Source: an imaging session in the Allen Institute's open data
# Somatostatin cells that need a running mouse and an empty screen

Somatostatin (Sst) interneurons are usually described as the visual cortex's answer to strong input. Large, high-contrast patterns excite them, and they inhibit the dendrites of nearby pyramidal cells. Their opponents, the VIP interneurons, prefer weak stimuli and running, and the two classes inhibit each other (Millman et al., 2020).

In one small patch of the anterolateral visual area (AL) of one mouse, two of six Sst cells behaved like the opponents. They were most active when the mouse ran in front of a blank screen. Pictures switched them off, and a missing picture let them climb, as VIP cells do. Three other cells were driven by pictures, and the sixth ignored the pictures and then responded strongly to a film. Cells with the same genetic label divided the work among themselves by stimulus, by timing and by the state of the animal.

## The cells and the experiment

AL is a higher visual area next to primary visual cortex. The six cells lay in one plane about 400 µm wide and 281 µm deep, probably in lower layer 2/3. They expressed the calcium indicator GCaMP6f and were imaged about 11 times a second. Activity is given as the percentage rise in fluorescence above rest; a silent cell reads a few percent. Timings and single-flash comparisons discount the indicator's slow decay, and timings are good to about 0.1 s.

The mouse, a male of nearly six months, was head-fixed on a running disc. It saw five minutes of grey screen, an hour of a change-detection task, five more minutes of grey, and ten repeats of a 30-second film. In the task, one of eight natural pictures flashed for 0.25 s every 0.75 s, and a lick just after the picture changed earned water. Of the scheduled flashes, 4,602 appeared and 195 were left out. The mouse had been trained on another picture set, and this was its fourth session with this one. It was moving for 85% of the task, ran faster than 15 cm/s for 56%, and earned few rewards.

I call the cells A to F. The measurements come from this session alone. Results from other work carry a citation, and the mechanisms are proposals.

## Two cells combine running with the absence of pattern

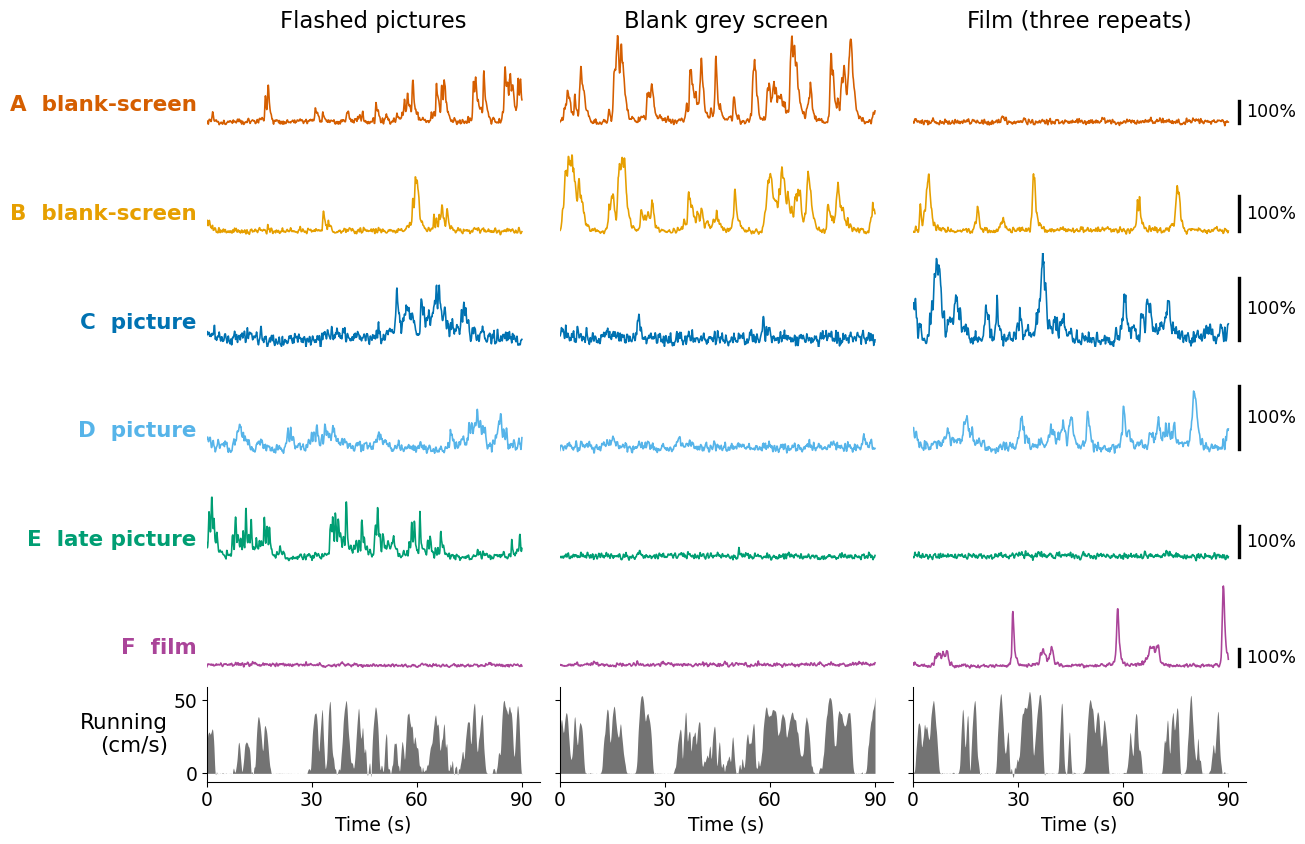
The figure shows 90 seconds of each kind of screen. During the final grey period, cells A and B sat 134% and 65% above rest while the mouse ran, and only 7% and 6% while it stood still. Then the film began. The mouse ran just as fast, about 31 cm/s, but A fell to 8% and B to 23%. A was almost silenced, while B still broke through at a few moments of the film. Neither running nor a blank screen was enough alone.

The task did not induce this behaviour, since both cells were already active during running in the opening grey period (52% and 76%). Nor did it come from the surrounding tissue, whose glow rose by only 5–8%. The pupil was narrower during the film, but A's suppression remained in moments of similar pupil size.

The two cells read the animal's state differently. On the final grey screen, A followed running speed with a delay of about 0.3 s and a correlation of 0.66, which stayed at 0.53 with pupil size and brain movement accounted for. B lagged by about 0.8 s, and its correlation fell from 0.47 to 0.18 under the same test. A is closely tied to locomotion. B may partly follow general arousal, although on the opening grey screen the pupil explained nothing that speed did not.

Half of this pattern is known. In primary visual cortex, running excites most Sst cells in front of a grey screen, but it also boosts their responses to large stimuli (Dipoppa et al., 2018). The surprise here is that in these two cells large stimuli cancel the effect. The simplest mechanism is a running-related excitation, perhaps cholinergic, opposed by visually driven inhibition. Parvalbumin interneurons could supply that inhibition, since they contact Sst cells in visual cortex (Walker et al., 2016). Withdrawal of excitation would look the same in these signals.

## The cells take turns within each flash cycle

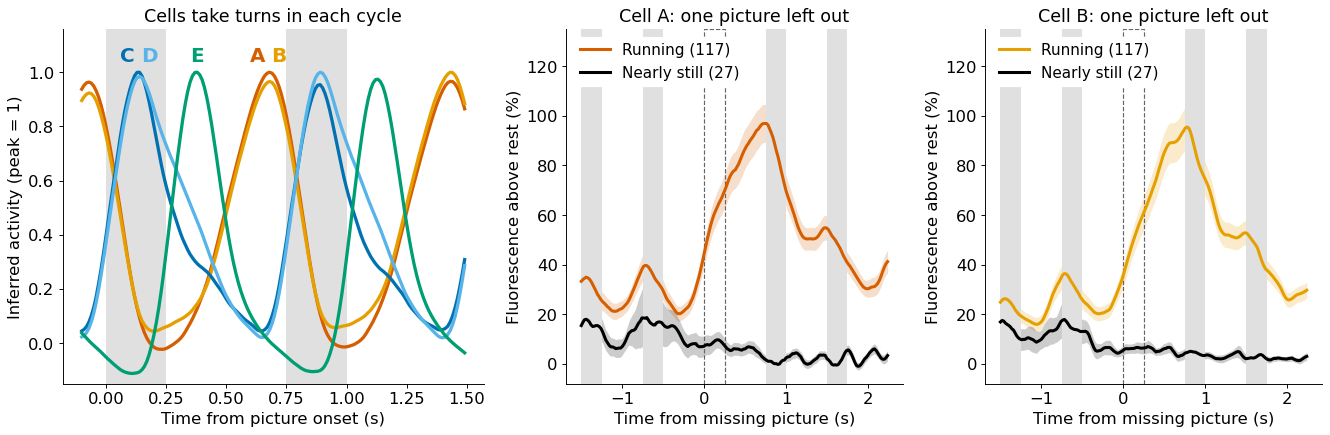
Shaded bars mark the pictures. In the left panel, activity passes through three stages every 0.75 s. Cells C and D peaked about 0.14 s after a picture appeared. Cell E stayed quiet during the picture and peaked at 0.38 s, just after it vanished. A and B fell to almost nothing within 0.2 s of picture onset, recovered during the gap and peaked at 0.68 s, just before the next flash. These times were the same in both halves of the hour.

E looks like a cell driven by the picture's disappearance, although with only one flash duration a long-delayed onset response is also possible. Running strongly amplified it: its response to its best pictures was 2.7 times larger during fast running than near standstill. D gained only 1.5-fold, and C was not amplified.

A and B were not indifferent to what had just been shown. At similar running speeds, A's activity in the gap varied threefold with the preceding picture, and its ranking of the pictures repeated between the two half-hours (correlation 0.99; 0.80 for B). Late in the task, most pictures left A below its level on steady grey at the same speed, but after its best picture it overshot that level about 1.6-fold. Suppression probably outlasts some pictures, while at least one is followed by a rebound or by excitation as it disappears.

If these cells inhibit their targets in the usual way, Sst inhibition here is not a single pulse after each picture. In a running mouse, and averaged over pictures, it covers nearly the whole cycle, with a different source at each stage.

## A missing picture releases A and B, but only during running

When a flash was left out (middle and right panels above), A and B kept rising until the next picture arrived. Across 117 omissions during running, they reached 94% and 91% above rest, compared with 46% and 30% at the same point in an ordinary cycle. Across 27 omissions with the mouse nearly still, they reached just 3% and 5%. The difference persisted at matched pupil size. C, D and E simply fell quiet.

Such ramps are a known signature of VIP cells viewing familiar pictures in this task (Garrett et al., 2020), and they invite reading as a signal of violated expectation. For these Sst cells a plainer account goes a long way: an omission is a longer stretch of blank screen. Before the missing picture was even due, A had reached 83% of its eventual activity and B 65%. A then held a plateau, and its climbing fluorescence mostly reflected accumulating calcium. In the last quarter-hour of the task, activity during omissions was 1.0 times (A) and 0.85 times (B) that on the steady grey screen that followed, at the same running speed. No extra surprise signal was needed, though a modest one could have been missed.

One result goes against this account. In the first quarter-hour, omissions evoked 1.5 times (A) and 2.0 times (B) the activity seen on the opening grey screen, an excess that was borderline in A but clear in B. It could be a rebound from inhibition, a fading response to surprise, or a difference in state between waiting and working. Release from visual suppression can explain the late responses, but perhaps not all of the early ones.

## One cell answers only flashes, another only the film

Cell F would have been written off as silent had the session ended with the task, during which it never exceeded 29% above rest. Early on it was faint and probably out of focus: its resting glow above the surrounding tissue grew fivefold over the hour. But in the last quarter-hour it was as bright as during the film, and still silent.

In the film it rose by 324–518% on all ten repeats, always about 28.3 s in, in a burst about 0.7 s wide. It also gave a usually smaller response between 6 and 11 s. Its time course correlated at 0.86 between repeats, against 0.65 for C and 0.44 for D, where chance reached about 0.1.

The mouse was at a standstill at that moment on every repeat, so F might have been signalling a stop. But the mouse had just braked on only five repeats. On the other five it had been still for at least two seconds, and the burst was just as large. F also ignored 85 abrupt stops in the last quarter-hour of the task. Something in the film evidently drove it.

E was the reverse. It reached about 300% in the last five minutes of the task, yet in the film it was no more active than on grey, and its repeat-to-repeat correlation was zero. A plausible guess is that F collects input from motion-sensitive neurons, and E from neurons that respond when a pattern abruptly disappears. Neither cell behaves like a general meter of local excitation.

## Three cells identify the picture, and a fourth reports speed

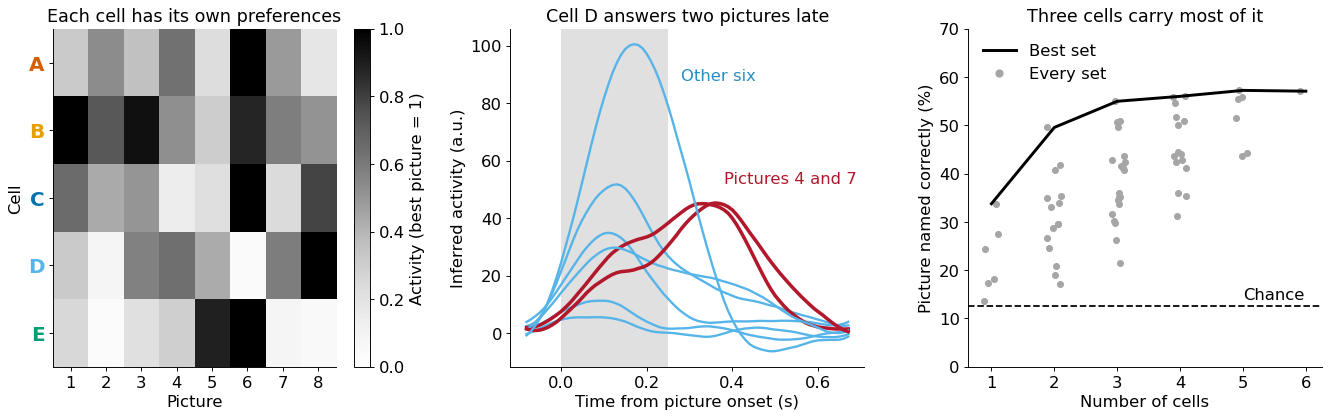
All five cells active in the task distinguished the pictures (left panel). E was especially selective, responding about six times more to two pictures than to the other six. The preferences of C, D and E held between the two half-hours, with correlations of 0.90–0.92. Timing also depended on the picture (middle panel). D peaked within 0.2 s for most pictures but at about 0.35 s for two of them, whether the mouse ran or not. Separate inputs responding to picture onset and offset could produce this.

On repeated flashes held out for testing, D alone identified which of the eight pictures was shown 34% of the time, where chance is 12.5% (right panel). D and E together reached 50%, adding C gave 55%, and all six cells gave 57%. These are the best combinations; an average trio reached 39%. On the first flash of a new picture, with the old one still lingering in their signals, the six cells managed a third at best. The pupil and running speed also varied with the picture, but together they reached only 29%.

Running speed was carried mainly by A, which alone predicted 48% of its flash-to-flash variance. B alone predicted under 10%, and the pair 53%. C, D and E together predicted about 5%. A and B, in turn, identified the picture only 21% of the time. One possible basis is selective wiring, with each cell sampling a different subset of excitatory neurons and receiving a different share of the running signal.

## Cells with similar jobs barely fluctuate together

The groups resemble each other in their averages, but they did not act as teams from flash to flash. With picture, running, pupil and slow drift accounted for, correlations among the five active cells ranged from −0.09 to 0.12, where chance reached about ±0.05. The strongest shared pattern held 25% of the variance, little more than the 20% expected of five independent cells. Measurement noise will have lowered these values somewhat.

C and D were the most closely linked pair, at 0.12. A and B, despite their nearly identical timing, were the most opposed, at −0.09. With the effects of running left in, they were still uncorrelated across the task (−0.03) and reached only 0.25 on the final grey screen. B and E were touching neighbours, 16 µm apart, yet they peaked at different stages of the cycle and shared essentially no variability (−0.03).

A and B may therefore obey the same rule through largely separate inputs. Beyond pictures and running, there is little sign of one common drive moving all the Sst cells together. There is also little sign that the picture cells are what silences A and B: their correlations with those two cells were small and of mixed sign.

## The mouse noticed changes that it did not report

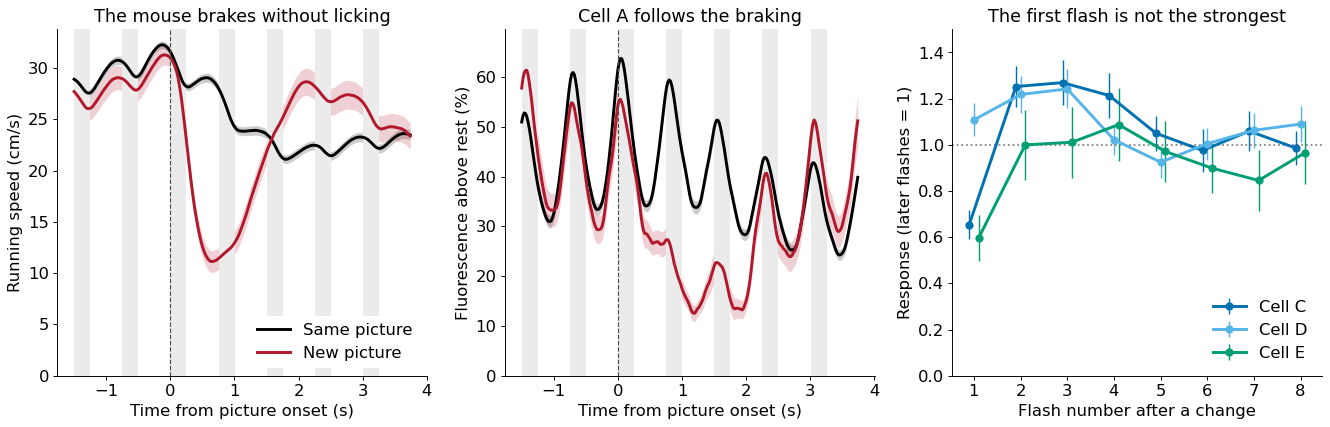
Judged by licking, the mouse was barely doing the task. It responded to 13% of 252 changes, compared with 14% of 35 sham changes, when the picture stayed the same, and 9% of comparable repeated flashes. Its legs told a different story (left panel). On 166 changes that it missed while running, it slowed from 31 to 12 cm/s, beginning about 0.2 s after the new picture appeared. It at least halved its speed on 76% of these changes, against 18% of comparable repeats. The change had been detected, but detection seldom led to a timely lick. Some answers simply came late: 20% of misses drew a lick during the next flash cycle, twice the usual rate.

This braking created an apparent change signal in cell A (middle panel), whose activity in the gap after a new picture dropped to 35% of its usual level. Yet that activity was 90% of what the animal's behaviour predicted, a shortfall within the uncertainty. The route is probably indirect: the picture changes, the mouse slows, and A loses its drive. B showed a later dip, to about 70% of the predicted level over the next two flashes, which behaviour did not explain.

The cells were poorer witnesses to a change than the running disc. On a scale where 0.5 is chance and 1 is perfect, the six cells separated missed changes from repeats at 0.66, and running speed did so at 0.78. Their early responses did not predict whether the mouse would lick (0.53), though there were only 32 hits.

## C and E start weakly on a new picture

Adaptation should make the first flash of a new picture the most effective. No picture cell clearly behaved that way (right panel above). For its preferred pictures, C gave a first response only 65% as large as its later ones. Its second response was 1.9 times the first (95% interval 1.6–2.3), and it settled by the fifth flash. The weak start remained when the mouse kept running through the change.

E also began weakly, at 60%, and braking explains only part of that. Against later flashes at the same running speed, its first response was still about 70% (95% interval 52–89%), although the deficit was unclear on the few changes without braking. D began at about its usual level, and its first response was roughly 40% larger when the preceding picture had also been one it preferred; both estimates depend on how the indicator's decay is discounted.

In C and perhaps D, then, recent drive seems to help the next response. Excitatory synapses onto Sst cells are known to strengthen with repeated use (Stachniak et al., 2023), which is a plausible cause. The indicator may contribute, because it responds more steeply when calcium is already raised, and C also responded less after an omitted flash. If the effect is real, C's targets get a brief respite from inhibition just when the scene changes.

## What this patch of cortex suggests

The average of these six cells would describe none of them. Some follow particular pictures, one waits for a moment in a film, and two are active when the animal moves and there is nothing to see. My guess is that those two restrain pyramidal dendrites when running raises excitability without visual evidence, and step aside when a pattern arrives.

Whether they are a distinct cell type is open. Molecular subtypes of Sst cells differ in how they follow running, but one survey found no significant difference in their visual responses (Bugeon et al., 2022). This mouse line also labels some parvalbumin cells, about 6–10% of labelled neurons in most areas and 3% in layer 2/3 of primary visual cortex (Hu et al., 2013), so no single cell's identity is certain. Six cells cannot say how common each role is, and the focus probably drifted, so early and late response sizes are not comparable. The session does show that suppression by pictures and ramping during omissions, usually credited to VIP cells, also occur among Sst-labelled cells in AL, and that in these cells they depend on an active, running animal.

